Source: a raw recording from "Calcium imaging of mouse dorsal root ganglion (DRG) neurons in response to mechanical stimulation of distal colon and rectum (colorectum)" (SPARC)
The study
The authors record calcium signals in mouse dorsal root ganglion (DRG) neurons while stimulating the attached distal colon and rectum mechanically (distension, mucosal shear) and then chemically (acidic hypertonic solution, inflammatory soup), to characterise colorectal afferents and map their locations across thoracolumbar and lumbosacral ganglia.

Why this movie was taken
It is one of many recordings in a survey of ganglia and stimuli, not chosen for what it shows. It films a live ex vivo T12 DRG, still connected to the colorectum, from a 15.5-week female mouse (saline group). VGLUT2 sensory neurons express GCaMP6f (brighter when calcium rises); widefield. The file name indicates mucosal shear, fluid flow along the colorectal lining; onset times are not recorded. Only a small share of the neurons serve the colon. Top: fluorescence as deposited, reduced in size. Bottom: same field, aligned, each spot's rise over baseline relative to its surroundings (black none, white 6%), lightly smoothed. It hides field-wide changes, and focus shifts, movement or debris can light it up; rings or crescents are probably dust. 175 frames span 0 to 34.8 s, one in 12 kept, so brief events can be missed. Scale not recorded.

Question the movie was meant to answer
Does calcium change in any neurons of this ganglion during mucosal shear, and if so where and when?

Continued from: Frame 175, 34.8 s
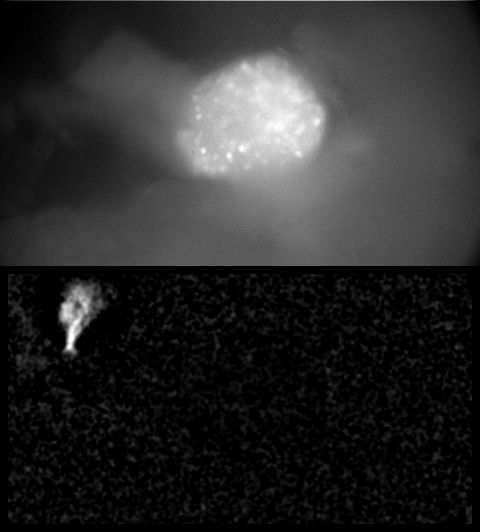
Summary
This T12 ganglion holds sensory neurons, only a few of which probably serve the colon. Shear should deform those neurons' endings and trigger spikes. Spikes that invade the soma open calcium channels, and GCaMP6f brightens until pumps and buffers clear the calcium, usually within 1 to 2 s (PMC6513768).

Most neurons stayed at baseline throughout. A few compact, soma-sized spots rose by about 1 to 3% in fixed places, in the raw fluorescence as well as in the change map. A marginal neuron beyond the bright row was already raised at the start and faded by about 3.8 s, rose again from about 19 to 22 s with a peak at 20.2 to 20.4 s, flickered at 25.4 to 25.8 s, and rose a third time from 30.4 to 33.6 s. A neuron at the margin away from the bright row gave brief rises at 1.4, 6.8, 10.2 and 11.2 s and a weak one at 19.4 s. A neuron near the bright row fired once at 7.6 s, gone by about 8.8 s. A neuron on the side of the dim tissue strip rose at 25.0 to 26.0 s. An inner neuron flickered at 20.6 s, rose from about 28.7 s, stepped up at 31 s and was still raised at the end. A blurred, deeper source waxed and waned from about 20 to 25 s while the ganglion drifted slightly, and is doubtful.

The strongest signal lay outside the ganglion: an anchored patch that collapsed and recovered at 5.4 to 6.0 s, leaned away for most of 8 to 27 s and ended close to its starting shape. As it brightens, the strip beside it dims, and it also fluctuates in other recordings of this ganglion, including one of distension. That fits swaying tissue or a fluid plume, not calcium in a cell or a sign of shear.

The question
The movie answers this partly. Calcium probably changes in about five scattered neurons, at the places and times above. The repeated return of signal to the same soma-sized spots makes noise unlikely, and the marginal neuron brightened both with the ganglion at its starting position and while it was displaced, which argues against movement. Small focus changes still cannot be excluded, and the rises at 6.8 and 19.4 s coincide with slight shifts of the ganglion. No strong or widespread response appears. Strong rises can be seen here: at the same focal plane, another shear recording and a distension recording of this ganglion show neurons rising by about 5 to 6% or more, and those strongest responders stay quiet in this one. Because shear onset is unrecorded, the movie cannot show that any rise was caused by shear, or that the neurons serve the colon.

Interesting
1. The marginal and inner neurons rose close together twice, near 20.5 s and near 31 s, but began and ended at different times. They could share a stimulus or peripheral territory, or simply coincide. Confidence is low. Repeated shear trials with logged onsets, full-rate traces and retrograde labelling from the colon would test this.

2. The neuron that fired at 7.6 s, near the bright row, brightens in the same place in three other recordings of this ganglion, two of shear and one of distension, where it gives several brief rises. It may fire spontaneously, or respond to both stimuli. Confidence that the site is active is fairly high; its drive is unknown. Recording without any stimulus, then with each stimulus alone, would separate these.

3. Several somata along the margin are much brighter at rest than their neighbours, yet show no clear transients here. They may express more indicator, lie closer to focus, or hold high resting calcium after injury during dissection. A rise of about 3% at one of them in the distension recording suggests that at least that one can still respond. The brightness difference is certain, but its cause is not. A calcium-insensitive reference marker, a viability dye and a depolarising potassium pulse would separate these.

4. Rises last from about a second to several seconds, which may reflect bursts in some neurons and slow or irregular firing in others. Confidence is moderate for the strongest and low for the rest. Recording spikes from the nerve while imaging, with and without flow, and blocking sodium channels would show whether spikes produce them.

